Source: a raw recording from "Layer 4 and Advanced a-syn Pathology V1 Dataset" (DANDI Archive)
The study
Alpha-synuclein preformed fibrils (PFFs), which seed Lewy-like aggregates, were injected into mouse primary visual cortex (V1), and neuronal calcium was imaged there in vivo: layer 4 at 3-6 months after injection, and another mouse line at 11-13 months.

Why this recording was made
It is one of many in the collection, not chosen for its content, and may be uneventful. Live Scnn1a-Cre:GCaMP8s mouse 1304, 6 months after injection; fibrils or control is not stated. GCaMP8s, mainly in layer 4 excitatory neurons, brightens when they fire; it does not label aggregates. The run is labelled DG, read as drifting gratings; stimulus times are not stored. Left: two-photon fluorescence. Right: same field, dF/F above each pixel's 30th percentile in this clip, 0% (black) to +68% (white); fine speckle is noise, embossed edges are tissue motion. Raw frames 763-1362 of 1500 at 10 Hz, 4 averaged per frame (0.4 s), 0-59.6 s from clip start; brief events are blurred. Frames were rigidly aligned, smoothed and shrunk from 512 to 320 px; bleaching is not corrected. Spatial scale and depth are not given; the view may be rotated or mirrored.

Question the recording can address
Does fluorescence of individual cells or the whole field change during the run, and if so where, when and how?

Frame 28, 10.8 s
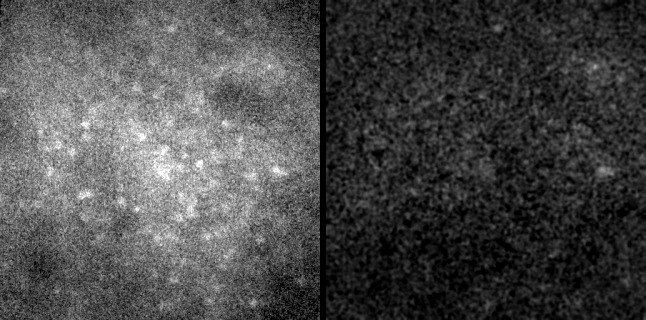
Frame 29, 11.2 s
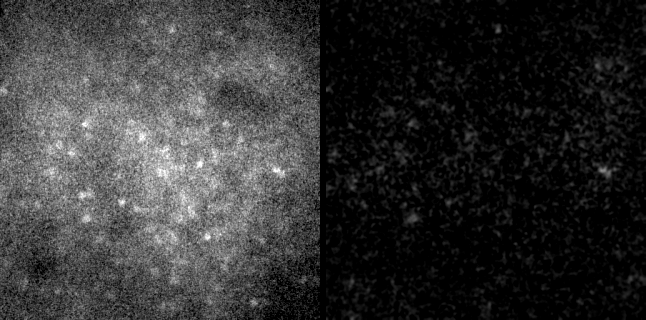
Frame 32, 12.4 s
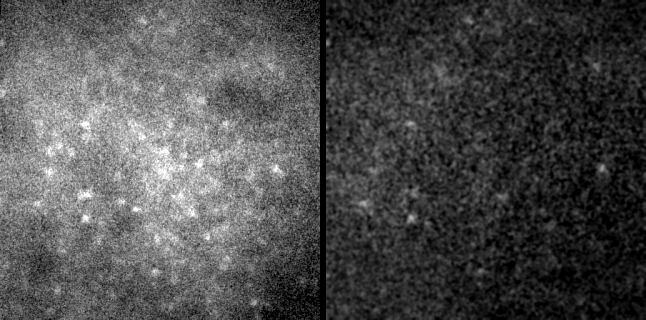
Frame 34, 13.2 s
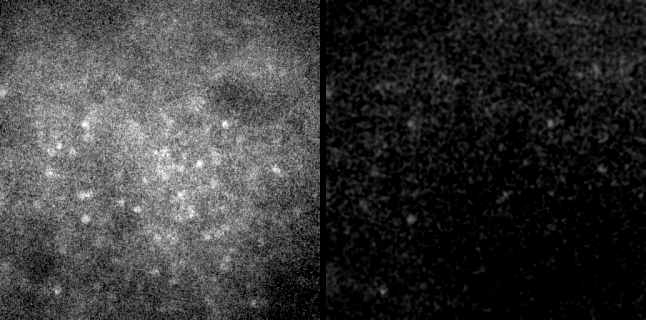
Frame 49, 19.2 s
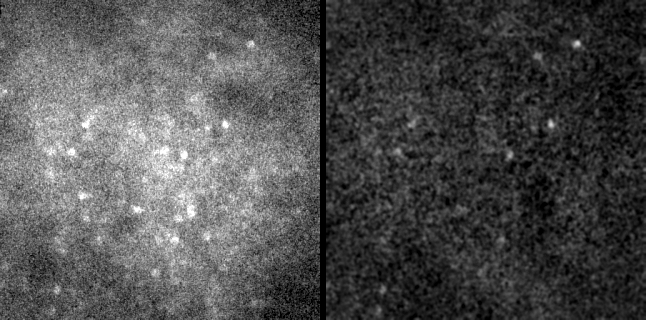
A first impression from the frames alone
Whole-field dips may fall on a roughly 4 s rhythm, as repeated stimulation might produce. The dips in the notes lie near 10.0, 18, 22, 26, 30, 34.4, 38, 42.8-46, 50, 52.8 and 57.6 s. Many gaps are close to 4 s or a multiple of it (26 to 30 and 46 to 50 s are the clearest). Drifting gratings are often shown at a fixed interval, and shared visual drive would lift layer 4 neuropil each time, so this could be the hidden stimulus clock. The fit is imperfect: dips are added at 37.2 and 5.6 s, and the signal stays low from 14.8 to 18 s. I matched the times by eye, dF/F clips at baseline, and similar swings occur in spontaneous runs. Breathing folded to a slow rhythm by the 0.4 s averaging, or slow vessel-tone cycles, could also contribute.

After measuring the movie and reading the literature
Four-second brightness rhythm suggests a hidden stimulus clock
In four of four visual-stimulation clips from three mice, visual-cortex brightness has a component repeating every 4 seconds that neither of two no-stimulus clips has, so the unrecorded stimulus was probably shown on a 4-second cycle.

The decisive tests, the stimulus log and the full 10 Hz run, are not available, so the cause is inferred. In this clip alone the rhythm is not secure once the frequency is searched for (p 0.03 to 0.41).

Layer 4 of visual cortex receives strong thalamic input, so gratings shown at regular intervals should lift its neuropil and many cells each time. The first reader saw dark moments spaced about 4 s apart and suspected the stimulus clock. Comparison with other recordings supports this.

In this clip the field swings from about -14% to +17%, with a narrow 0.25 Hz peak equal to another at 0.10 Hz. Fifteen of 21 dips fit the clock predicted from the other movies, against 8.4 by chance. The other six do not.

The 0.25 Hz component leads its neighbouring frequencies in four of four stimulation clips, from three mice, and in neither of two spontaneous clips. It survives in neuropil-only pixels, and the three held-out stimulation clips jointly exceed all 20,000 simulated noise sets. Cells follow it: 31, 23, 52 and 62 of 150 are locked, against 11 and 10 in spontaneous clips; in mouse 1304's other clip one other frequency locks slightly more (27). Cell timing repeats between halves of the clip only in stimulation runs.

Whether the cycle starts with acquisition is less sure. Peaks lie within about one second of each other, but with one vote per mouse this is p 0.11.

Averaging four frames and cutting exactly 60 s sharpen a 4 s peak, but the spontaneous clips had the same treatment and lack it. Averaging removes about 90% of breathing-rate signal. Heartbeat aliasing at the raw frame rate is not removed, but would need an unlikely match in three mice. Measured motion does not explain the rhythm, although vertical shifts do carry some of it, most in mouse 1845. Amplitude scales with brightness, which argues against a screen leak, less cleanly in 1304's other clip. Axial motion was not measurable.

The best explanation is a 4 s stimulus cycle, perhaps 2 s blank and 2 s grating, the split being a guess from the folded shape. The clock explains only 2-18% of field variance, so many visible dips reflect other activity. I could not recover the stimulus order.

The record gives no period and no source paper was found. Grating-evoked neuropil responses in mouse visual cortex are established (PMC5519560), as are layer 4 neuropil responses in Scnn1a mice (PMC6971207). What remains new is an estimate of this archive's stimulus period. It says nothing about fibrils, since treatment is not given. The spontaneous controls are three months younger after injection.

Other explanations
1. Spontaneous slow fluctuation that happens to line up: about 5%. For: this clip alone is insecure under AR(2)/AR(4) when searched, and most variance is off the clock. Against: 4 of 4 DG, 0 of 2 spontaneous; held-out DG jointly 0 of 20,000.
2. Breathing or heartbeat aliased to 0.25 Hz, or a vascular rhythm: about 2%. The 4-frame mean passes only 10-12% at 2.25 and 2.75 Hz, so breathing would need a raw swing of about 35-40% dF/F. Heartbeat near 10 Hz could alias at the raw frame rate without that loss, but would have to hold within about 1/60 Hz in three mice and spare spontaneous runs (inference; neither was recorded).
3. Screen light leaking into the detector: about 1% as main cause. It would also follow the stimulus. Against: amplitude rises with brightness (r 0.61-0.73 in DG) and surround-subtracted cells are locked. The extrapolated zero matches the dark level in the main clip (174 and 174), is near it in 1087 (209, dark 181) and 1845 (174, dark 208), but is well below it in 1304a (90, dark 193), so a small leak is not excluded there.
4. Stimulus-locked tissue motion or focus change: about 2% as main cause. For: y shift has extra 0.25 Hz power in DG (1.6-7.1 times neighbours; 1.5-2.2 in spontaneous), strongest in 1845. Against: shifts are under 0.3 px and regressing them out keeps 92-108%. Axial motion was not measurable.
5. Arousal or movement evoked by each stimulus: still the stimulus clock; may contribute; untested.

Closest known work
Nearest: PMC5519560 (opened in passages): two-photon imaging of mouse V1 layer 2/3; neuropil responds strongly and more reliably than cells to gratings shown at a fixed interval, and its stimulus-independent modulation is coherent over at least 200 um. Same: grating-driven neuropil. Differs: layer 2/3, OGB/GCaMP6s, known 0.5-0.6 s gratings with 1.5 s grey, no fibrils. Left as new: only the estimate of this archive's unstored period.
PMC6971207 (opened in passages): Scnn1a-Cre layer 4 in V1; neuropil responds to phase-reversing gratings (about 0.5-1.2% dF/F). Same: cell class and neuropil. Differs: one-photon endoscope, GCaMP6f, familiarity training.
PMC7092962 (opened in passages): more V1 cells respond to gratings from layer 2 down to layer 4. Differs: cell bodies, 6.5 s gratings, 13 s blanks.
PMC8643497 (opened in passages): fibril-seeded mice, two-photon layer 2/3 somatosensory cortex. Differs: area, layer, whisking rather than gratings.

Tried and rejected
- Stimulus order from trial-to-trial similarity of cell patterns: no repeating sequence; lag curves in DG resemble those in spontaneous runs.
- A 20 s super-cycle, hinted at by autocorrelation here (0.34) and in 1845 (0.28): absent in 1304a (0.07) and 1087 (-0.02).
- Fixed phase from run start as proof: fails with one vote per mouse (p 0.11), so reduced to suggestive.
- Dip counting as main test: works here, weak or near chance in the other three DG movies.
- The stated 9% chance rate for locked cells was replaced by the count at other frequencies (medians 10-13 of 150).
- First motion test failed on a software argument and was rerun.
- Could not run: 10 Hz full-length spectrum, stimulus log, same-age spontaneous run of this mouse.

